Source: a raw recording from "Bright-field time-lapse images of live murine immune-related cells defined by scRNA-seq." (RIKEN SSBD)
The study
Single live mouse cells were filmed in bright field (Nikon Ti2-E, 20x objective), then isolated by an automated cell picker and profiled by single-cell RNA sequencing, which gave each cell its type. One set covers three mouse cell lines (T cell, leukemia, hematopoietic progenitor), apparently imaged as a mixture (inferred from the file name); another covers primary blood mononuclear cells.

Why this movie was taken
It is one of many recordings, collected to pair label-free images of live cells with a sequencing-defined type. This cell was assigned to the T cell line. No treatment, stimulus or control is recorded; medium, temperature and substrate are unknown. Greyscale transmitted light, one focal plane, no reporter: brightness is optical contrast and depends on focus. 30 frames, 1 min apart, 0 to 29 min. The field is a 32 x 32 µm crop, enlarged 4x (0.08 µm per pixel as shown; original 0.32), with fixed contrast and no frames dropped or averaged. The crop appears re-centred on the cell in each frame (inferred), so travel across the dish cannot be read.

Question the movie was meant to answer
What do the outline, shape and internal texture of a single live T-line cell look like over 29 min, and do they change?

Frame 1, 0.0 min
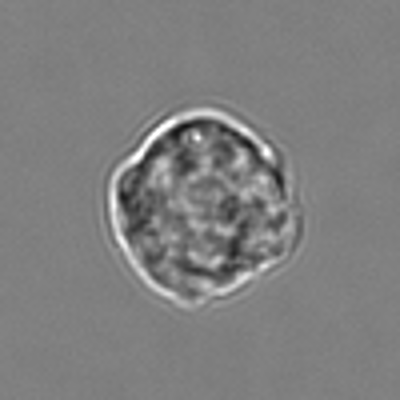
The system is a single living cell of a mouse T cell line, filmed unlabelled before picking and sequencing. Such lines are typically transformed and proliferating: a large nucleus fills most of the cell, surrounded by a thin layer of cytoplasm holding mitochondria, vesicles and ribosomes. An actin-myosin cortex under the membrane sets the shape. Where cortical tension holds evenly the cell rounds up; where actin pushes outward, or the membrane detaches from the cortex, the edge bulges as a ruffle or bleb. The movie probes how far this balance, and the organelles within, shift over 29 minutes without any recorded stimulus.

Right now the cell is intact and probably loosely attached or resting on the substrate. It is about 15 µm across, well above the 6 to 8 µm of a resting mouse T cell, as expected for a growing line. Its outline is not a smooth circle: shallow shoulders and a low, fainter-edged bulge on one flank suggest that the cortex is locally uneven, perhaps with small protrusions. The interior is densely granular, with a small refractile body near the margin, probably a vesicle or lipid droplet. A faint rounded area near the centre could be nuclear, but one focal plane cannot establish that. There is no sign of a cleavage furrow or of shrinkage.

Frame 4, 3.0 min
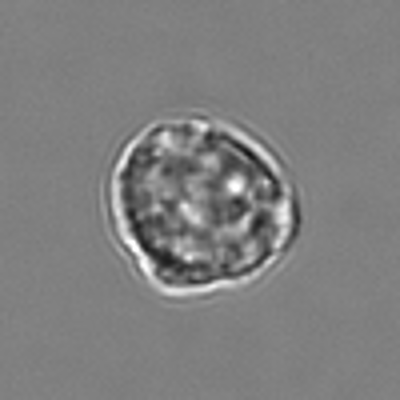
The cell keeps remodelling its surface without a net change in size, as expected of a live cortex in which contraction and protrusion are only locally out of balance. The shoulders present at the start give way to a rounder, gently scalloped outline at 1 and 2 min. By 3 min a new blunt corner projects beside a shallow indentation, and a low lip stands out on another flank. The cell stays about 15 µm across, so this looks like redistribution of the surface rather than swelling or shrinkage.

Turnover within a minute or so fits small ruffles or blebs; bright field cannot tell actin-driven from pressure-driven bulges. A loosely held cell rolling through the focal plane could also contribute. Organelles shift or leave focus just as fast: the marginal refractile body is gone by 1 min, and the bright spot deeper inside at 3 min cannot be identified as the same one. The faint central rounded area does not persist clearly, which weakens its reading as the nucleus.

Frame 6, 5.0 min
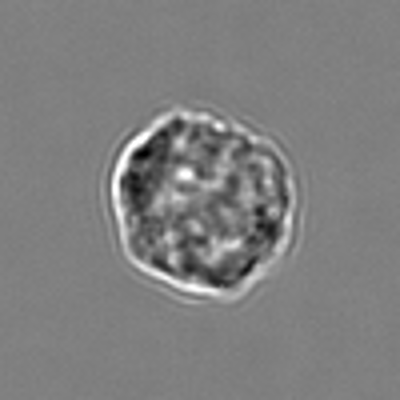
The cell's surface imbalance peaks briefly and then eases. The corner beside the indentation outlasts its first minute and pushes slightly further out at 4 min, while the opposite flank tapers and a shallow cap swells on a third side. By 5 min the cap and taper have receded, leaving a more compact, faceted outline still about 15 µm across. Bulges that rise and subside this fast fit local cortical weakening followed by renewed actin-myosin tension, though ruffling remains possible.

The cap is not clear like a fresh bleb: it holds a bright granule and is set off from the interior by a curved boundary. That line may be a nuclear edge or old cortex; one focal plane cannot tell.

The interior is rearranged each minute. A bright body reappears in a new place at 5 min after none stood out at 4 min, so it cannot be tracked. Rolling could contribute, but a rigid turn in the focal plane alone would not remove the bulges.

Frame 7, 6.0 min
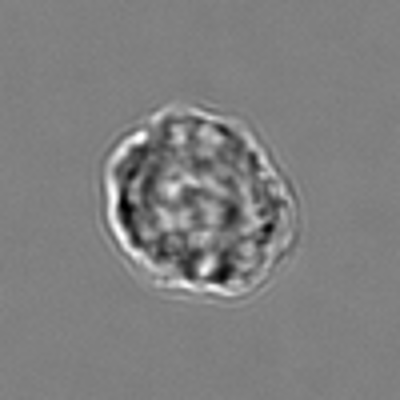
The cell's brief compaction does not hold. By 6 min its cortex is uneven again, and low protrusions form on several sides at once. A notch now separates a low cap from the neighbouring flank, where the bright cell edge stops abruptly. On the opposite flank a pale, faint-edged lip extends past the dark granules that lay close to the margin at 5 min. The cell is still about 15 µm across, so it is again redistributing its surface rather than growing. The pale lip probably holds few organelles, as a thin ruffle or young bleb would, but a slightly different focal level could also fade its edge.

Inside, the compact bright body seen at 5 min is gone, and another lies against the margin far from it. Whether one vesicle moved or two passed through focus cannot be told. Curved bands on both sides now frame a rounded central region, which may be the nucleus surrounded by granular cytoplasm; it needs to persist to be convincing.

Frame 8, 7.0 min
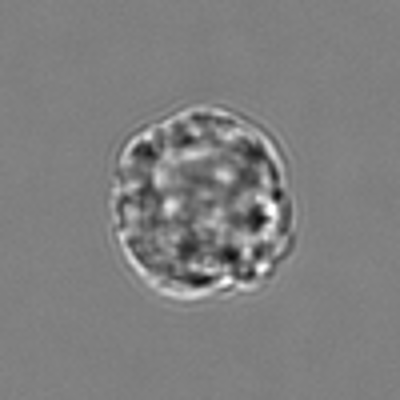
The cell rounds up over most of its perimeter, while the flank that carried the pale lip becomes the most irregular. The notch beside the cap softens to a shallow dip, as renewed cortical tension would do. On the lip's side, a cleft now sets off a cluster of small knobs, and thin, faint-edged membrane still extends beyond the granules. Irregularity on the same flank for two frames makes a purely momentary focus effect less likely. The knobs contain dark and bright granules, so they are probably small folds or blebs already holding cytoplasm. Whether this flank is becoming a stable pole is open. The cell remains about 15 µm across, with no sign of fragmentation.

The paired bands that framed a possible nucleus do not persist, which weakens that reading; a smoother area bordered by a partial arc now lies off-centre. The bright body at the margin is lost, and a bright crescent beside a dark granule appears on the irregular flank. Organelle movement and cell rolling both remain possible.

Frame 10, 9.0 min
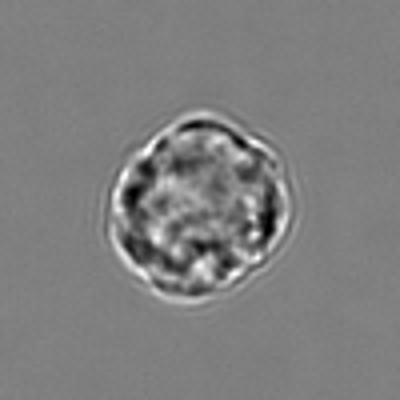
The cell draws in its most irregular flank while its cortex loosens elsewhere, so that flank did not become a lasting pole. The knobs and cleft are gone by 8 min, leaving a faint-edged, slightly angular margin. By 9 min a continuous bright edge runs along it. Renewed actin-myosin tension probably pulled the small folds or blebs back in, although rolling could have hidden some of them.

Meanwhile a short lip appears along another stretch of the edge at 8 min, and by 9 min the cell has a blunt cap, a thin-edged shoulder beside it and a low lobe on the opposite side. The cell is still about 15 µm across, so it continues to redistribute its surface.

Dark patches now form a broken belt beneath the edge around a smoother centre. Organelle-rich cytoplasm around a central nucleus could look like this, but the belt is darkest within about 1 µm of the bright edge, where a cell edge alone produces a dark band in this contrast. It is therefore weak evidence for a nucleus.

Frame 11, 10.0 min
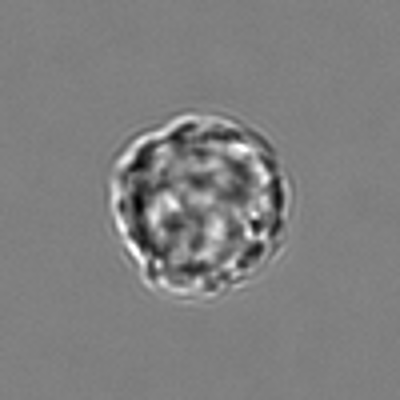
The cell pulls much of its surface back toward a rounder shape, as a cortex regaining even tension would do. The blunt cap flattens and the thin-edged shoulder merges into a smooth arc by 10 min, though a shallow dip still marks one side of the cap. The low lobe opposite persists, with a small corner at its edge, so relaxation is incomplete. The cell's outline encloses about 5 to 10% less area than at 9 min, but it stays close to 15 µm across, and a change this small could come from focus.

The broken dark belt survives a second frame, but it still hugs the inside of the bright edge, so it probably reflects edge contrast more than a layer of organelles and does not outline the nucleus. The smoother centre has become coarsely mottled: chromatin, nucleoli or organelles above the nucleus could all produce this, as could a focal shift. Near one margin, bright spots around a dark granule lie about where similar spots sat at 9 min. Their pattern does not match closely, so they may or may not be the same vesicle group, and how far the cell rolled this minute stays open.

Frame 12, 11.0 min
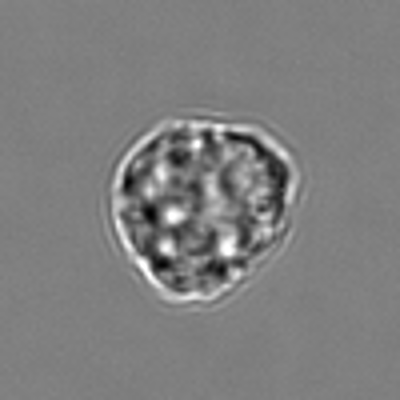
The cell does not complete its rounding. Its cortex shifts to a faceted, lopsided shape, with a blunt corner pushing out on a flank that was an even arc at 10 min, while the adjoining side flattens toward a narrowed end. The dip beside the old cap and the small corner on the low lobe are both smoothed away. Local cortical weakening or actin-driven protrusion at the corner, with tension drawing in other regions, would explain this, as would the cell turning to show another profile. It remains about 15 µm across.

The dark belt now follows the new corner and is broken elsewhere, moving with the edge as edge contrast would. Several compact bright bodies stand out, three well inside the cell, probably vesicles or lipid droplets. So many sharpening within a minute more likely reflects rolling or a focal shift than new organelles. The interior as a whole keeps a weak likeness to its 10 min pattern, best after a turn of about 20° in the image plane, so a modest turn is possible and a large roll is not established.

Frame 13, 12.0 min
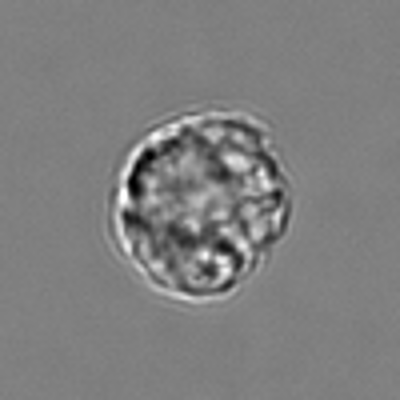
The cell becomes clearly two-sided: its cortex holds one half in a smooth arc while the other half breaks into several low lobes. The blunt corner seen at 11 min is gone. In its place, a stepped shoulder, a rounded bulge and a basal lobe are separated by indentations, the deepest beside the basal lobe. The cell remains about 14 to 15 µm across. Locally weak cortex or ruffling would produce such lobes, and their granular contents suggest organelle-bearing cytoplasm rather than fresh, clear blebs.

The interior divides similarly, with a smoother area toward the even flank and vesicle-like bodies crowded among the lobes. The smoother area may be an off-centre nucleus, and the arrangement could be an early polarity, but it is one frame old. The compact bright bodies are about as numerous as at 11 min but now gather toward the basal lobe, where they surround a dark spot, instead of lying scattered through the cell. No turn in the image plane brings the interior back into line with its 11 min pattern, so a simple in-plane roll does not explain the change; out-of-plane rolling, a focal shift or organelle movement remain possible.

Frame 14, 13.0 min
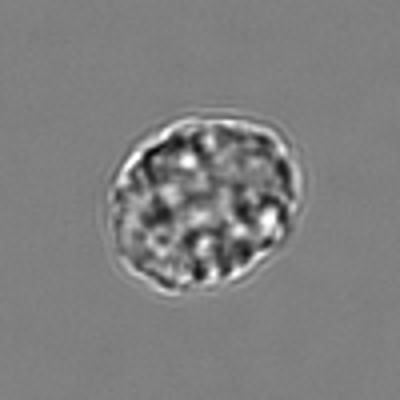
The cell draws its lobed half back into one continuous outline, so the two-sided shape of 12 min was transient and its hint of polarity is not supported. The stepped shoulder, rounded bulge and deep indentation are gone. A smooth arc and a flattened stretch of edge replace them, leaving an oval cell of about 13 by 15 µm. Renewed actin-myosin tension probably pulled the lobes in, though rolling could have carried some out of profile.

The smoother area that might have been an off-centre nucleus is now coarsely mottled, and a less granular patch lies near the formerly lobed shoulder, so neither can be called the nucleus. Several compact bright bodies, probably vesicles or lipid droplets, are again spread through the cell after their basal gathering at 12 min. Their number hardly changes while their places do, which fits movement or passage through focus better than organelle turnover. A small dark spot ringed by bright ones, now on the opposite side of the basal region, cannot be matched confidently to the earlier cluster.

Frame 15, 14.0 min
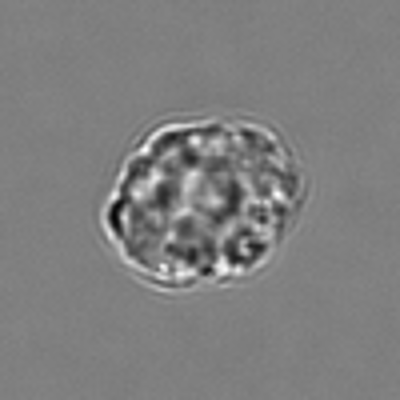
The cell's brief return to one continuous outline fails, and its surface lifts or folds at several separate places. On one flank a faint-edged lip extends outward, and a shallow basal notch adjoins a thin rim beyond the bright granules. At the opposite, more pointed end, a uniform dark crescent free of granules lies between the outer edge and a bright inner curve. A young bleb would look like this, with membrane peeled off the cortex and fluid filling the gap before organelles enter. However, the crescent is less than 1 µm deep and no darker than the band that lined the smooth flank at 12 min, so edge contrast at a sharply curved end, or a fold seen edge-on, could produce it; only the bright inner curve sets it apart. The cell keeps the oval form of 13 min, about 13 by 15 µm, so this is again local redistribution.

Most compact bright bodies inside are lost again, while small ones line the basal edge, so focus or rolling still limits tracking. Dark arcs now partly frame a smoother central area, possibly the nucleus, but earlier outlines like this did not last.

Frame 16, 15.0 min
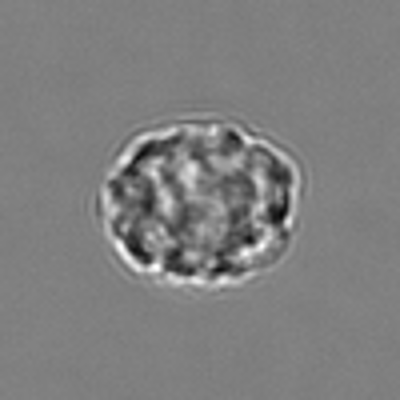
The cell loses the dark crescent at its pointed end within a minute, while its surface lifts on the opposite basal flank. Where the crescent lay, granular cytoplasm now reaches the edge. Blebs in other cells typically expand for 10 to 30 s and retract over 1 to 2 min as cortex re-forms beneath the membrane and is drawn in (PMC4632591), so this loss would fit retraction or refilling, but also a fold or curved edge turning out of profile. The new cap is pale and finely textured, lying between a faint outer edge and a bright inner curve lined with dark granules. It is probably a bleb or thin ruffle holding few organelles. The faint lip above it has given way to a firm edge and the basal notch is lost.

The cell stays oval for a third minute, about 13 by 15 µm, while its long axis turns by roughly 30°. The interior pattern does not turn with it, so reshaping or an out-of-plane roll fits better than a simple spin. Dark patches again line much of the edge, probably as edge contrast. A smoother, partly arc-bounded area lies within, but it does not match the one framed at 14 min, so it cannot be called the nucleus.

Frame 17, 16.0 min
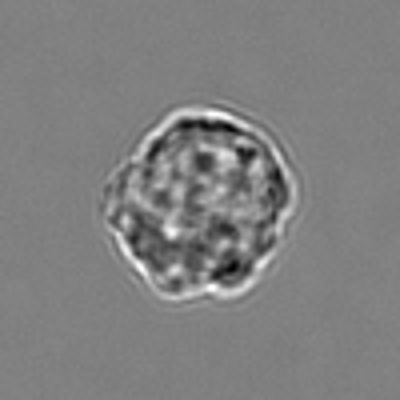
The cell loses its flattened oval shape and spreads to about 15 µm in both directions, while its surface folds at new places. Its outline area grows by only about 5%, which need not mean swelling: the cell may have turned to show a broader profile or relaxed along its short axis. The pale cap on the basal flank is gone, with a firm edge now backed by granular cytoplasm. Losing it within a minute fits rapid bleb retraction or refilling, though turning could also hide it. A new faint-edged lip stands out on the far side flank, and a notch splits the basal edge into two low granular lobes. Elsewhere the cortex holds a smooth arc, so tension again looks uneven around the cell.

The arc-bounded smoother area is lost, weakening it as a nuclear outline. Several discrete dark spots now lie in the half under the smooth arc; they could be nucleoli, condensed chromatin or organelles, and one frame cannot tell.

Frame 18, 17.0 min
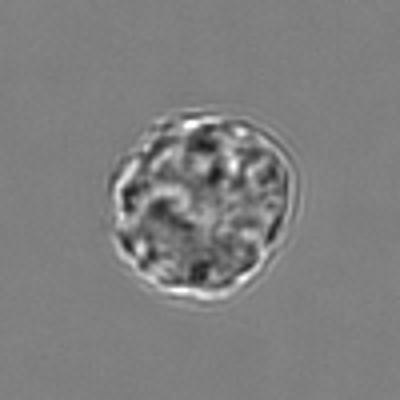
The cell swaps which parts of its surface are taut and which are loose. The basal notch closes and its two lobes merge into one continuous edge, while the side lip draws in to a thin rim, leaving a rounder cell still about 15 µm across. Renewed actin-myosin tension would do this. Meanwhile the flank that held a smooth arc at 16 min loosens: its edge breaks into short, overlapping segments with faint membrane beyond them, as small ruffles or folds would look. A shallow indentation persists on the flank opposite the former lip. Rolling could also bring a rougher face into profile.

The dark belt under the former arc is broken up, and the discrete dark spots cannot be matched one to one, so they gain no support as nucleoli. A bright hook now curves over a dark patch at the border of a smoother basal area. This could be an indented nuclear edge or a curved organelle, but it is new this minute.

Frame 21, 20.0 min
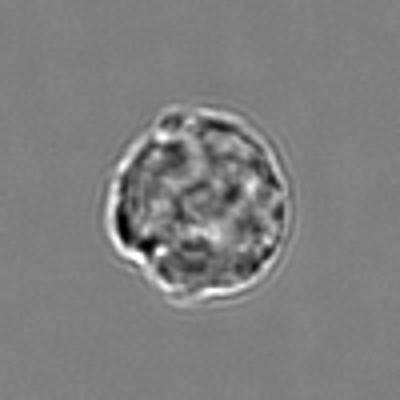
The cell keeps trading taut and loose stretches of surface, ending with two sharper deformations on a body still about 14 to 15 µm across. The flank that was broken into short segments at 17 min becomes a stepped dip at 18 min and a smooth arc at 19 min, as renewed cortical tension would produce. By 20 min a small knob holding dark material stands out at that arc's end, marked off by a bright spot at its base; it is probably a small bleb or fold already containing cytoplasm. A blunt basal corner at 19 min outlasts the minute, and a clear indentation now separates its lobe from the neighbouring rounded flank. Rolling could contribute to both.

The bright hook is gone by 18 min, so it gains no support as a nuclear edge. Dark crescents relocate each minute and are darkest about 0.8 µm inside the brightest stretches of rim, as edge contrast would be, so they do not outline the nucleus.

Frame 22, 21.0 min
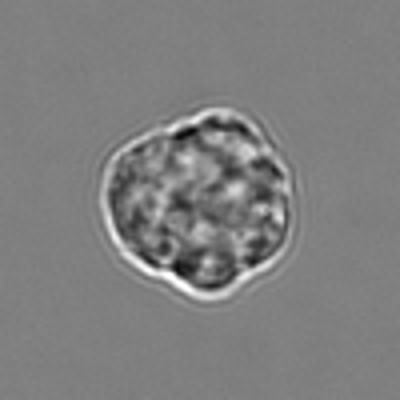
The cell absorbs its sharpest deformations and redistributes its surface into broader, blunt projections. The small knob is gone, leaving a slightly stepped but continuous edge beside a new blunt corner. Bleb retraction or unfolding under renewed cortical tension would explain this, although the knob could also have merged into the corner or rolled out of profile. The sharp basal indentation softens to a shallow dip, and a second dip now borders the basal lobe on its other side, narrowing it. The lobe holds a bright spot surrounded by darker material, so it is probably cytoplasm-filled rather than a clear young bleb. The cell remains about 15 µm across, so this does not suggest swelling or shrinkage.

The bright body at the old indentation is lost, while a dark spot ringed by bright ones appears nearby, possibly a vesicle. Similar patterns have come and gone with focus, so it cannot be linked to the earlier cluster. No nuclear outline stands out in the mottled interior.

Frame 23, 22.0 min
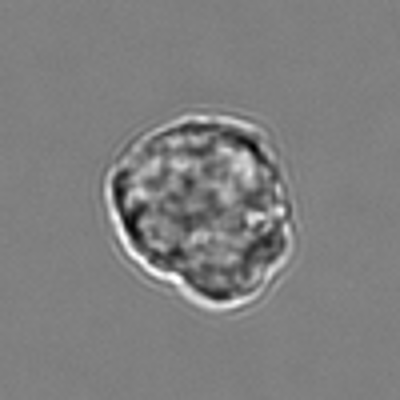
The cell smooths one side of its surface while folding the other more sharply. The blunt corner seen at 21 min flattens into a broad arc, as renewed cortical tension would do, although a thin, faint-edged rim now extends beyond the dark band at the arc's end, probably a low ruffle or shallow bleb. The basal lobe widens, and the indentation beside it sharpens again. That fold has now lasted in some form since 20 min, longer than most here, so it may mark a locally sustained contraction. On the neighbouring flank, a notch with bright spots sets off a new angular lobe filled with dark, granular material, so it is not a clear young bleb. The cell stays about 15 µm across.

Bright bodies near that notch lie close to where similar ones sat at 21 min; if they are the same vesicles, a large roll is unlikely. The dark spot ringed by bright ones is lost, and the interior still shows no convincing nuclear boundary.

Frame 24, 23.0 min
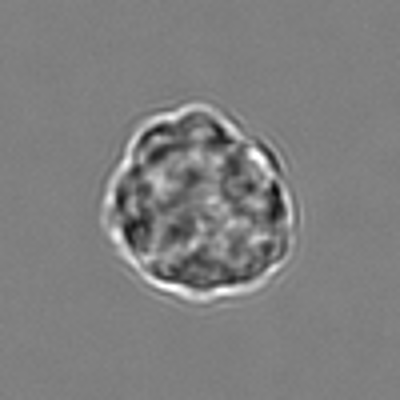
The cell moves its surface slack from the basal side to the opposite flank. The basal fold that had lasted since 20 min opens out, and its lobe flattens into a nearly continuous edge with only a slight central point, so any sustained contraction there has ended. Meanwhile the broad arc opposite breaks into two rounded lobes with a shallow dip between them. Both contain dark and bright material, and a curved dark boundary partly separates them from the main body. That line could be old cortex beneath bulging membrane, or a nuclear edge. The cell remains about 15 µm across.

Beside these lobes, where a thin rim stood at 22 min, a granule-free dark crescent now lies outside a bright inner band, resembling the cap at 14 min. The rim may have grown into a young bleb, although a fold seen edge-on would look similar.

The notch and its bright bodies are lost together, so rolling again cannot be excluded.

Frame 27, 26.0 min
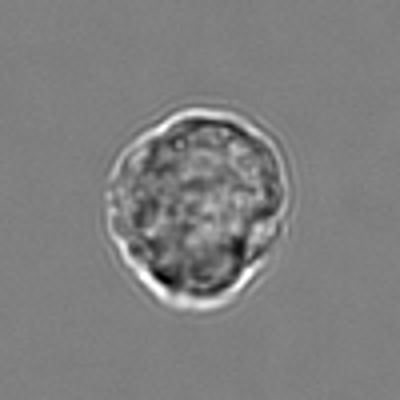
The cell relocates its surface slack three times, ending smooth on one half and cleft on one flank. By 24 min its paired lobes merge into a compact oval, while the granule-free crescent spreads along the flank as a narrow band instead of swelling. It is gone by 25 min. That favours shallow membrane lifting or a fold over the discrete growing bleb I suggested at 23 min. A small pale cap near the base at 24 min is also lost within a minute, leaving an angular corner at 25 min as a blunt projection pushes out on the opposite flank.

By 26 min renewed cortical tension has probably flattened both. Near the former projection, a pale wedge separates an indented dark boundary from a thin outer edge, as if membrane bridged a retracting cortex; an overlapping fold or rolling could look similar. The cell is slightly elongated, about 14 by 16 µm. A small ring near the smooth edge is probably a vesicle, but no nuclear boundary is convincing.

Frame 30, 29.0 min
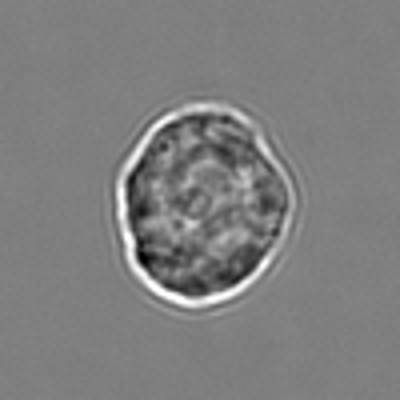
The cell ends the recording with its surface drawn into a taut, nearly continuous outline, after one more round of bulging. At 27 min a small dome about 3 µm wide, pale and nearly free of granules, rises from the formerly smooth end: the most bleb-like bulge in the movie. By 28 min that end is broadly rounded and granular to the edge, as if cortex had re-formed beneath the membrane and the dome had retracted or filled, though rolling could hide it. The pale wedge narrows to a slit and is lost, while a thin pale cap at the base at 28 min is gone by 29 min.

The final oval, about 14 by 16 µm, keeps only shallow dips and a blunt corner. Its even edge fits restored cortical tension, but a focal shift may sharpen it. A central arc enclosing a small ring could be nuclear, but is one frame old.

Over 29 minutes, shape and texture change every minute, while size stays nearly constant and no lasting pole, division or fragmentation appears.

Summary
The cell behaves as a soft body inside an actin-myosin cortex that is never evenly balanced for long. Where tension weakens or actin pushes, the surface probably lifts as blebs or ruffles; where tension returns, it is drawn in. That mechanism is inferred from shape, since nothing is labelled. From 0 to 11 min, low shoulders, lips and corners form and subside on changing flanks. At 12 min half the cell breaks into granular lobes, which merge into one outline by 13 min. An oval form then lasts from 13 to 15 min while its long axis turns, and is lost at 16 min. A pale cap stands out at 15 min and is gone at 16 min. A basal fold lasts from 20 to 22 min, longer than most features, then opens at 23 min. A pale dome about 3 µm wide rises at 27 min and is gone at 28 min. The cell ends at 29 min with a taut, nearly continuous edge. Vesicle-like bodies and dark patches change every minute, and the dark band beneath the rim is mostly edge contrast. Rolling or focus may contribute throughout.

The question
The movie answers this partly. The outline and shape clearly change: the cell is scalloped at 0 and 9 min, an oval of about 13 by 15 µm at 13 to 15 min, rounder with a knob and indentation at 20 min, and a smoother oval of about 14 by 16 µm at 29 min. Outline area stays within about 10% of its mean, with no division, fragmentation or lasting pole. The texture is always coarsely granular and its pattern is largely lost each minute, but one focal plane cannot separate organelle movement from rolling or focus. No nuclear boundary persisted. Three other recordings assigned to this line show that the appearance varies: one lone cell of about 17 µm keeps a nearly fixed outline, one holds a large round inclusion, and one follows a cell that bulges early and looks smooth later, while touching neighbours. So restless remodelling occurs in this line but does not define it.

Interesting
1. The cell raises pale caps that are lost within about a minute (15, 24 and 27 min; the dark crescent at 14 min is less certain). They could be blebs, meaning brief membrane detachment from the cortex; blebs elsewhere expand in 10 to 30 s and retract over 1 to 2 min (PMC4632591), so one-minute frames would catch each only once or twice. Confidence is moderate for the 27 min dome and lower for the others, as folds can look similar. Filming membrane and F-actin labels every few seconds, with and without myosin inhibition, would test this.

2. The cell remodels constantly without keeping a front or rear; even the 12 min two-sided shape vanished. Its outline barely resembles itself a minute later (correlation about 0.14, against 0.8 for the steadiest cell of the line). It may lack an adhesive or chemical cue, or differ in cortical state. The absence of a lasting pole is fairly secure in profile; the cause is a guess. Labelling the centrosome and comparing ICAM-1 or chemokine exposure with plain medium, after checking that the line carries the receptors, would test it.

3. The cell's interior pattern is mostly lost within a minute, and its bright bodies regroup rather than disappear from 11 to 13 min. Turning one frame in the image plane to fit the next matches it little better than frames many minutes apart, so in-plane spinning alone does not explain this. The steadier cell keeps much more of its pattern under the same imaging, so one-minute sampling is not the whole reason. Out-of-plane rolling, a focal shift and active organelle movement all remain, and I cannot choose between them. Rapid z-stacks with a nuclear label and surface beads would separate them, and would also show whether bulges truly retract.

